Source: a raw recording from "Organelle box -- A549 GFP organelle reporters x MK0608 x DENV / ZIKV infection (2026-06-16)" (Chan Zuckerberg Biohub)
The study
Live human A549 lung adenocarcinoma cells carry one GFP organelle marker and one mCherry virus reporter. Wells combine MK-0608, an inhibitor of viral genome replication, or DMSO with no infection or infection by the matching virus. This collection was not chosen for what any one movie shows.

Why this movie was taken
It is one of 16 fields of well D6 (Zika virus plus 30 µM MK-0608); fields may overlap and are not independent replicates. Uninfected DMSO, uninfected MK-0608 and Zika DMSO wells were filmed alike. Top left: GFP-G3BP1, a stress granule marker (maximum projection, perhaps not the cells' whole depth). Top right: label-free phase, one plane. Bottom left: mCherry pAL17, the ZIKV translocation sensor; from general knowledge, such sensors are anchored in the endoplasmic reticulum and enter the nucleus once cut by viral protease. Bottom right: merge, GFP green, mCherry magenta. Spinning-disk confocal, 0.353 µm per pixel. Four frames, at 0, 6, 12 and 18 h after the first; filming began a few hours after virus addition, exact time and dose not given. Fluorescence has gamma 0.7 and fixed contrast and can saturate; bleaching, drift and focus are uncorrected. Cells can move, divide or detach unseen between frames.

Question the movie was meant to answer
In Zika-exposed cells given MK-0608, do the distributions of G3BP1 and the sensor change over 18 h, and in which cells?

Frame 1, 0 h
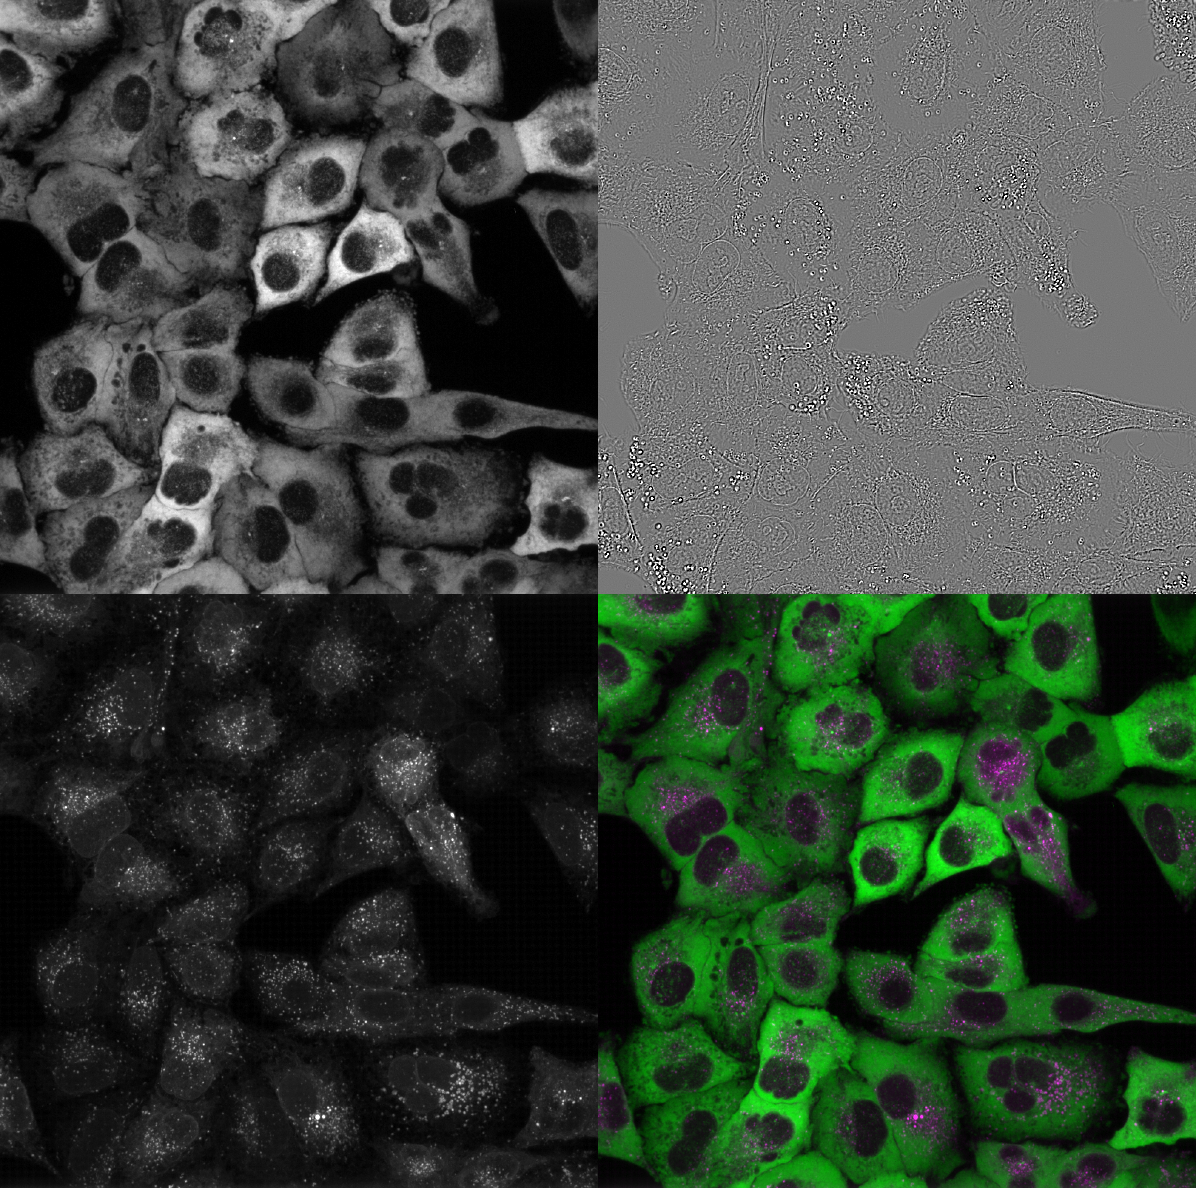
These A549 epithelial cells have been exposed to Zika, whose plus-strand RNA is translated at the ER into a polyprotein that the viral NS2B-NS3 protease helps cut. The viral polymerase NS5 then copies the genome, and MK-0608, a nucleoside analogue, should stop that step. Entry and translation of incoming genomes could continue, but protease should stay scarce. The sensor asks whether protease accumulates, since cleavage would free mCherry from the ER to enter the nucleus. G3BP1 asks about stress: when translation initiation stalls, it condenses with untranslated mRNA into granules, a response Zika is known to dampen in other work.

At this point G3BP1 is spread through the cytoplasm and excluded from nuclei, with only a few small bright spots in some cells, so there is no widespread stress granule response. Its level varies between cells, probably through differing expression. The sensor is mostly in perinuclear puncta over a faint cytoplasmic haze, and no nucleus is clearly filled. The puncta may be lysosomes or aggregates holding mCherry. Two adjoining cells, one rounded and one tapered, carry more sensor, but brightness alone does not show cleavage. Several cells have lobed or multiple nuclei, and some hold many refractile vesicles or droplets. Neither reporter shows which cells are infected.

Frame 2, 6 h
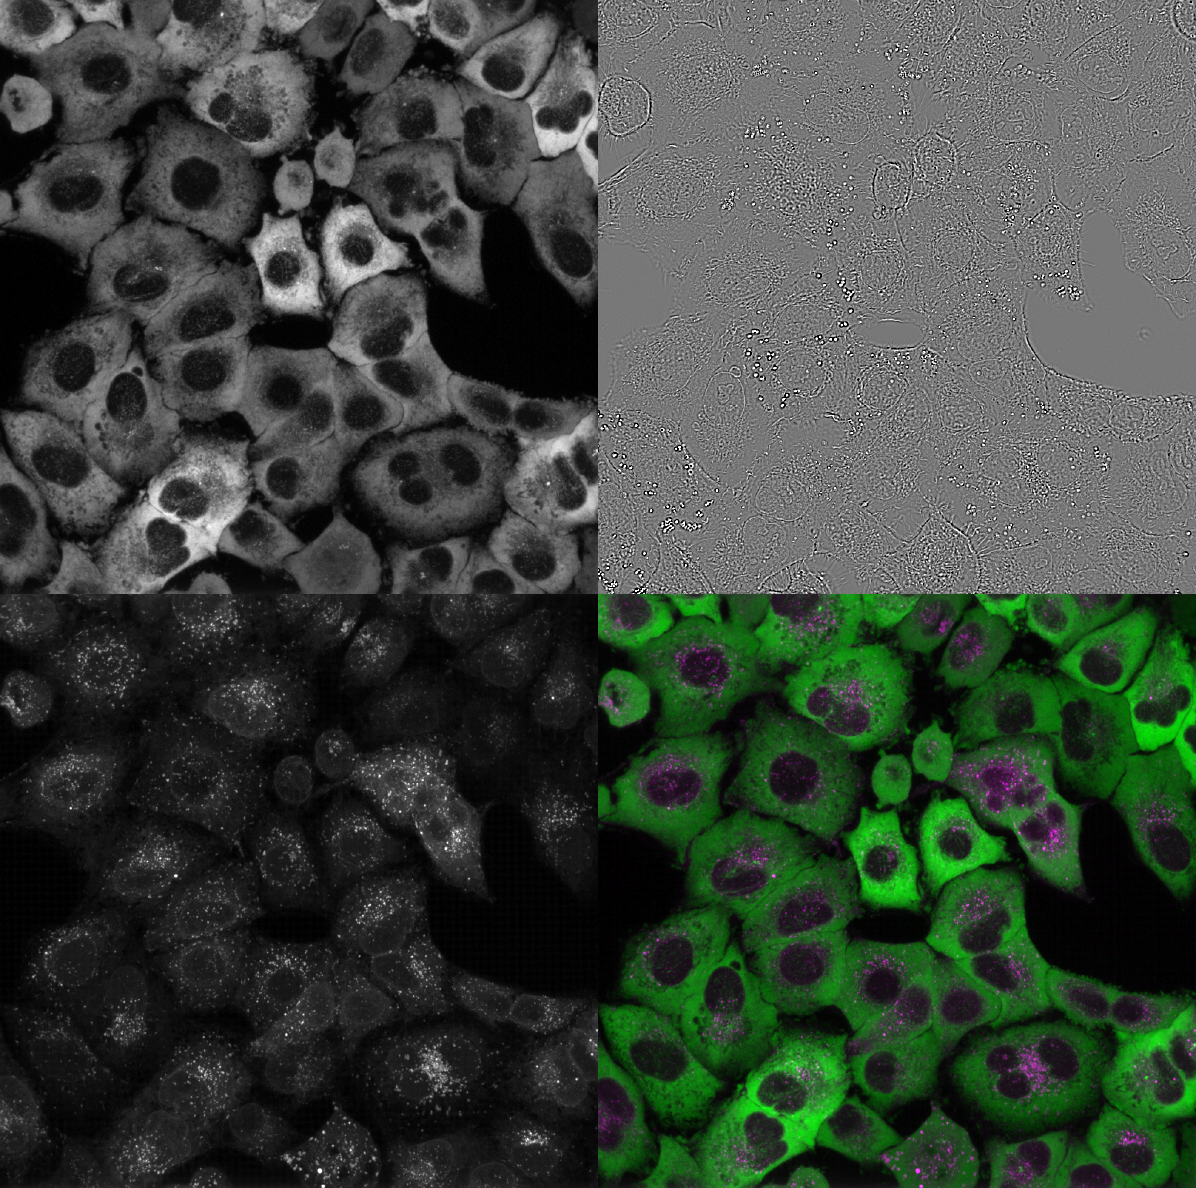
The cells keep moving and dividing through this interval, with no visible sign of protease build-up or translational arrest. G3BP1 stays dispersed in the cytoplasm, with only sparse bright spots, and no interphase nucleus has clearly filled with sensor. This does not yet credit MK-0608, because a Zika field without drug looks much the same at this time. Protease is probably still too scarce to detect with or without the inhibitor.

Two small rounded cells sit where one cell with high G3BP1 lay before, just above its two bright neighbours. They are probably its daughters, still re-spreading, though six hours passed unseen. Other cells have spread into part of the central gap. The sensor-rich pair persists: the rounded member has flattened and the tapered one has drawn in its tail, without nuclear filling. In the large multinucleate cell, sensor puncta have gathered between the nuclei, as lysosomes or late endosomes carried inward along microtubules might. Division is caught directly in a rounded cell at the left edge, where G3BP1 fills the whole cell except a dark, irregular mass of condensed chromosomes and fine retraction fibres hold it to the substrate. A cell at the lower edge, with coarse sensor puncta and no nucleus excluding G3BP1, is probably also in mitosis, its nuclear envelope open, so its sensor location says nothing about protease.

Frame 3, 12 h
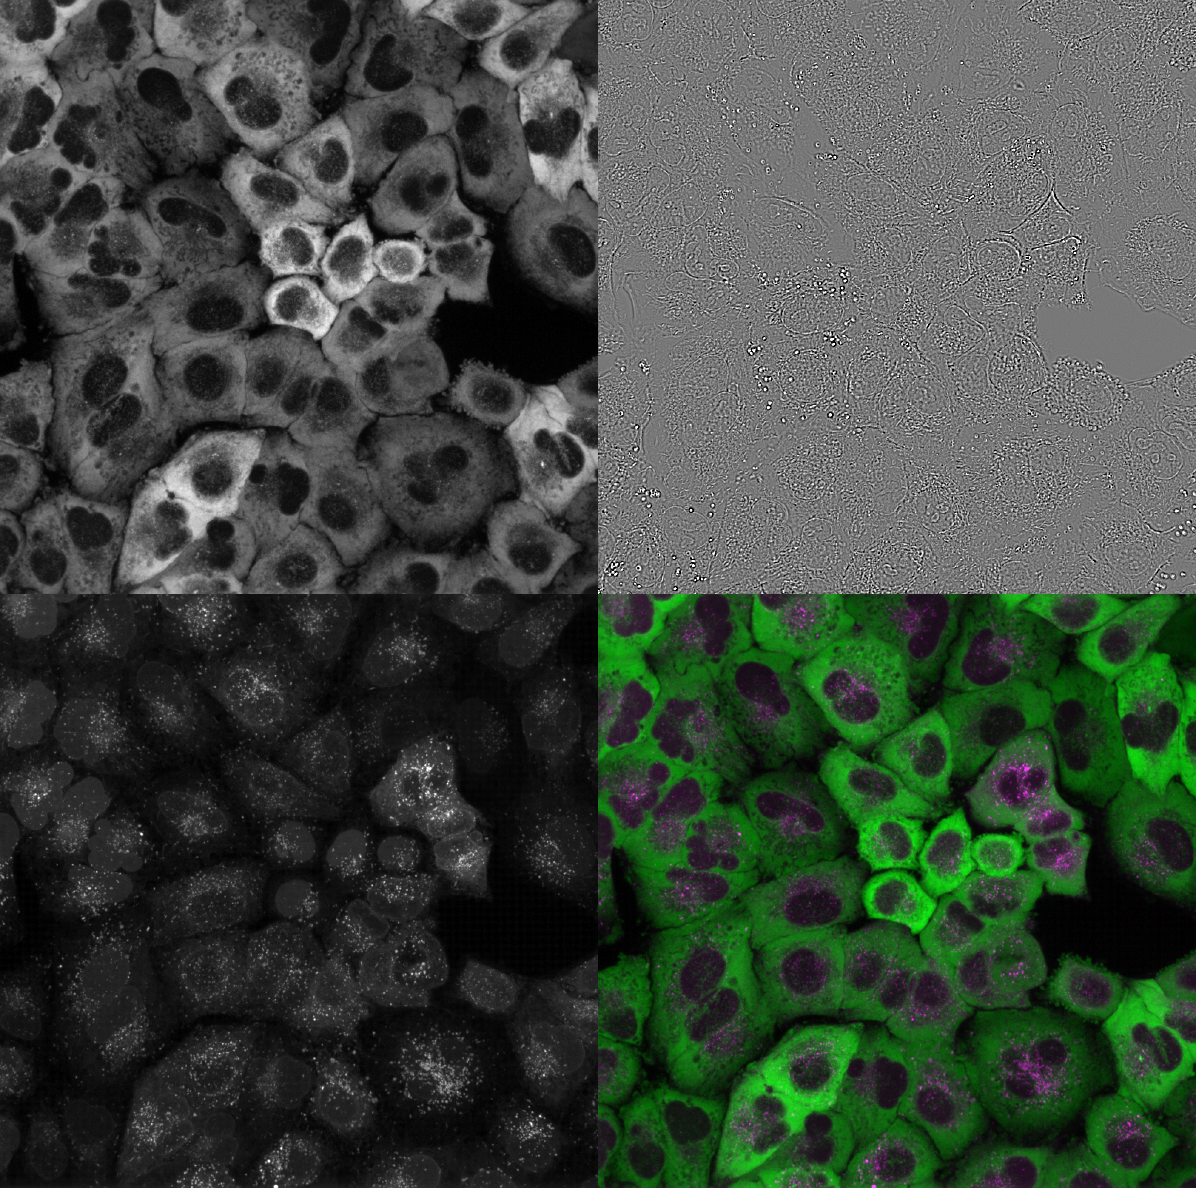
Sensor mCherry now reaches the nucleus in a minority of cells, which points to viral protease at work despite MK-0608. At the left side of the field, lobed and multiple nuclei stand out as smooth discs in the sensor channel, with fainter ones in the small G3BP1-rich cells. Roughly a fifth of measurable nuclei hold more than twice the sensor of the cytoplasm around them, against under a tenth before. The haze around these nuclei is also thinner than around others, as expected if mCherry leaves the ER for the nucleus rather than simply being made in larger amounts. Uninfected fields, with or without drug, show no such change, so basal cleavage or leakage is an unlikely source. In a Zika field without drug about two thirds of nuclei are already filled and many cells hold granules, so the response is weaker or later here. Protease could come from incoming genomes or residual copying; in Vero cells Zika RNA synthesis starts 10 to 12 h after infection [PMC4862633]. Many cells at the left seem to have migrated in, so their nuclear signal cannot be dated to this interval.

G3BP1 stays dispersed, so even these cells show no stress granule response. Proliferation continues: the two G3BP1-rich cells have probably become four, the presumed daughters above them have spread, and a cell beside the central gap is in mitosis, its G3BP1 surrounding a dark chromosome plate. The tapered sensor-rich cell has probably divided too, yet its nuclei remain darker than their cytoplasm, so passing through mitosis does not by itself fill a nucleus.

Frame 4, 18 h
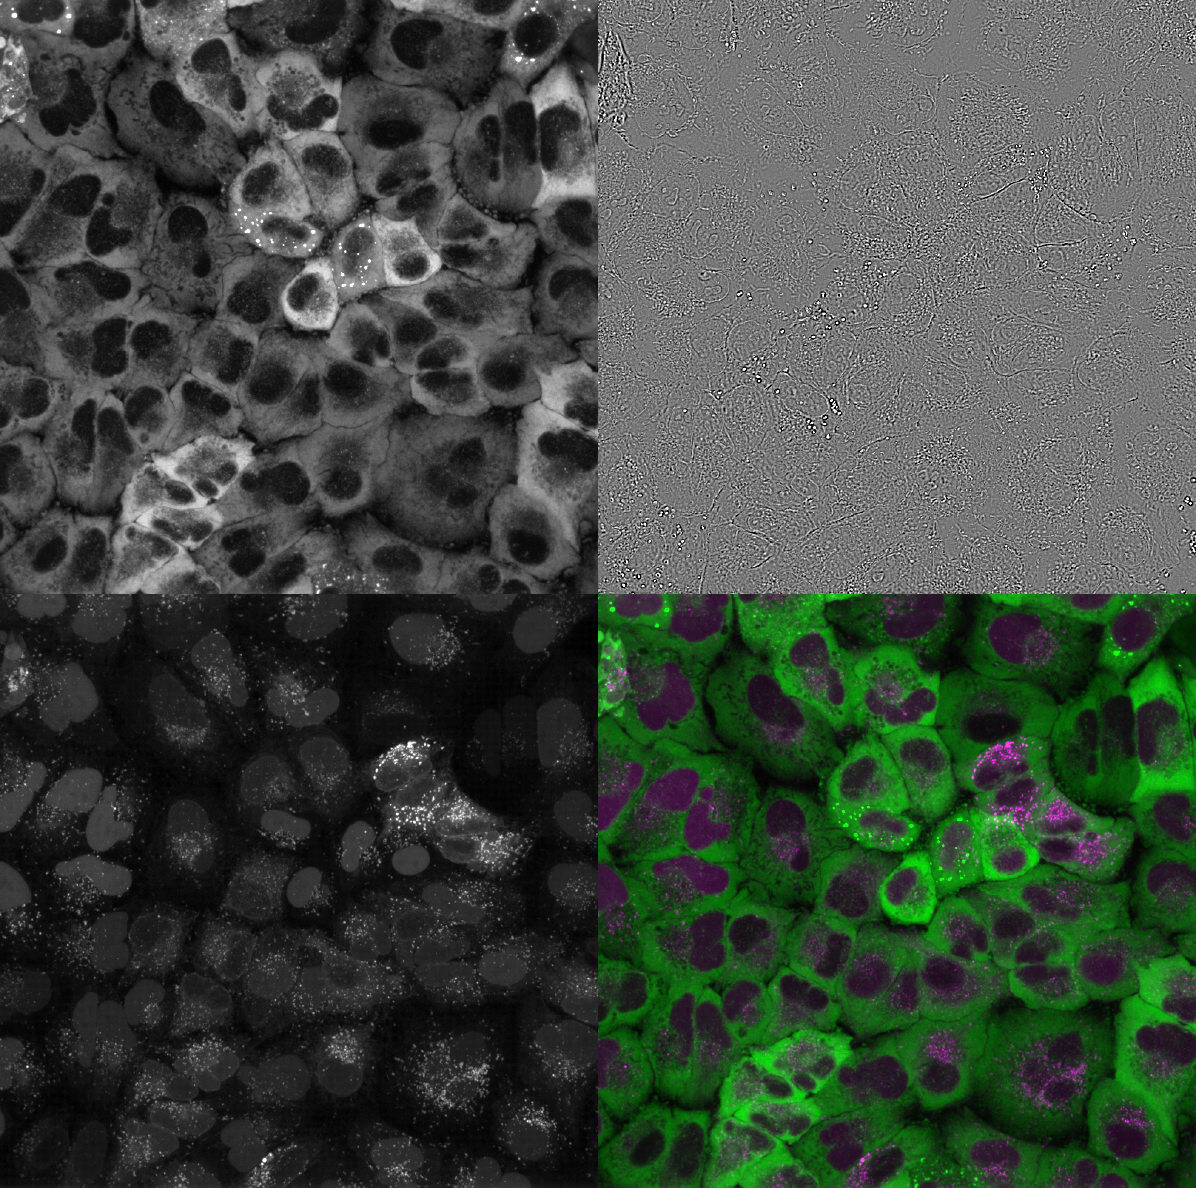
A minority of cells have now condensed G3BP1 into coarse cytoplasmic granules, the first clear stress granule-like response. They include two of the small G3BP1-rich cells, the upper one beside two granule-free neighbours, one near the upper right, and others at the upper left and lower edges. This suggests stalled translation, perhaps through PKR sensing viral RNA. High G3BP1 expression alone does not explain it: several of the brightest cells have no granules, and equally bright cells in uninfected wells form none. In the G3BP1-rich cluster the two granule-bearing cells keep less dispersed G3BP1 than their two granule-free companions, probably because part of the pool has moved into granules.

Nuclear sensor has also become commoner and stronger, including in granule-bearing cells: about half of measurable nuclei now exceed twice their surrounding cytoplasm, which has lost sensor haze. Uninfected nuclei stay unfilled, so protease building up despite MK-0608 is the likely cause. In a Zika field without drug about four fifths of nuclei are filled, more brightly, and granules are far more numerous, so the drug probably delays or weakens infection rather than stopping it. The link between the reporters is loose: two G3BP1-rich neighbours and the left-hand cells have sensor-filled nuclei without granules. In the sensor-rich group, nuclei stay darker than the cytoplasm despite probable further division, so neither high expression nor mitotic mixing readily explains nuclear filling.

Cells have closed the central gap by spreading and division, although a wrinkled, G3BP1-bright cell at the upper left edge may be dying.

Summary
Zika entry delivers RNA that can be translated into the viral protease before any genome is copied, while MK-0608 should block the copying that amplifies it. The sensor reports protease by releasing mCherry from the ER to the nucleus, and G3BP1 reports the cell's stress response when translation stalls. At 0 h G3BP1 was dispersed and the sensor lay mainly in perinuclear puncta, with no clearly filled nucleus. At 6 h this was unchanged, while cells moved and divided. By 12 h roughly a fifth of measurable nuclei, at the left and in the small G3BP1-rich cluster among others, held more than twice the sensor of their cytoplasm, but stress granules were still lacking. By 18 h about half did, and a minority of cells had coarse G3BP1 granules. Most cells stayed attached and filled the central gap, so there was no widespread cell death. Three uninfected fields, with or without drug, showed neither change, whereas a Zika field without drug showed both by 12 h and more strongly. The pattern therefore suggests Zika protease activity that MK-0608 delays or weakens but does not abolish.

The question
Largely answered for this field. Both distributions change, in overlapping but different sets of cells. Nuclear sensor appears at 12 h and extends to about half of measurable nuclei at 18 h, while the sensor-rich group keeps nuclei darker than the cytoplasm. Granules appear clearly only at 18 h, in scattered cells of varied G3BP1 level, and many cells with sensor-filled nuclei have none. A second field of the same well behaves alike, with filled nuclei and a few granule-bearing cells by 18 h. At 18 h a Zika field without drug had about four fifths of nuclei filled and several times more granules. Partial suppression is plausible: in Vero cells 7-deaza-2'-C-methyladenosine, the compound known as MK-0608, cut Zika RNA about 50-fold at 22 µM and several thousandfold only at 45 µM or more [PMC4862633]. These are single wells, and dose, infected fraction and viral RNA are unknown, so the size of the drug effect cannot be given. Six-hour gaps and migration prevent most cells from being followed.

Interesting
1. Probable relatives diverge. Two cells of the four-cell G3BP1-rich cluster have granules at 18 h and two do not, although all four nuclei hold similar sensor and nuclear sensor was already present in the cluster at 12 h. The granule-bearing pair keeps less dispersed G3BP1. Protease may precede a variable stress response. Confidence is moderate for the divergence and low for its cause, because kinship is inferred. Test with imaging every 10 minutes, then staining for double-stranded RNA and phosphorylated eIF2α.

2. The sensor-rich group gains intense puncta, but its nuclei stay darker than the cytoplasm. These cells may be uninfected, or hold sensor in lysosomes or aggregates that protease cannot reach. Uninfected cells also carry perinuclear puncta, so puncta as such do not need virus. The pattern is clear, its cause uncertain. Test with LAMP1 and NS3 staining, and by expressing protease directly.

3. Lobed and multiple nuclei are common from 0 h, and the lobed nuclei at the left are among the first to show sensor. They are also common in uninfected wells, so they probably belong to this cell line rather than to infection. They might still alter infection or sensor processing, through failed cytokinesis or fusion, but coincidence is likelier. Confidence in a link is low. Test by scoring nuclear shape against sensor and viral RNA across all wells.

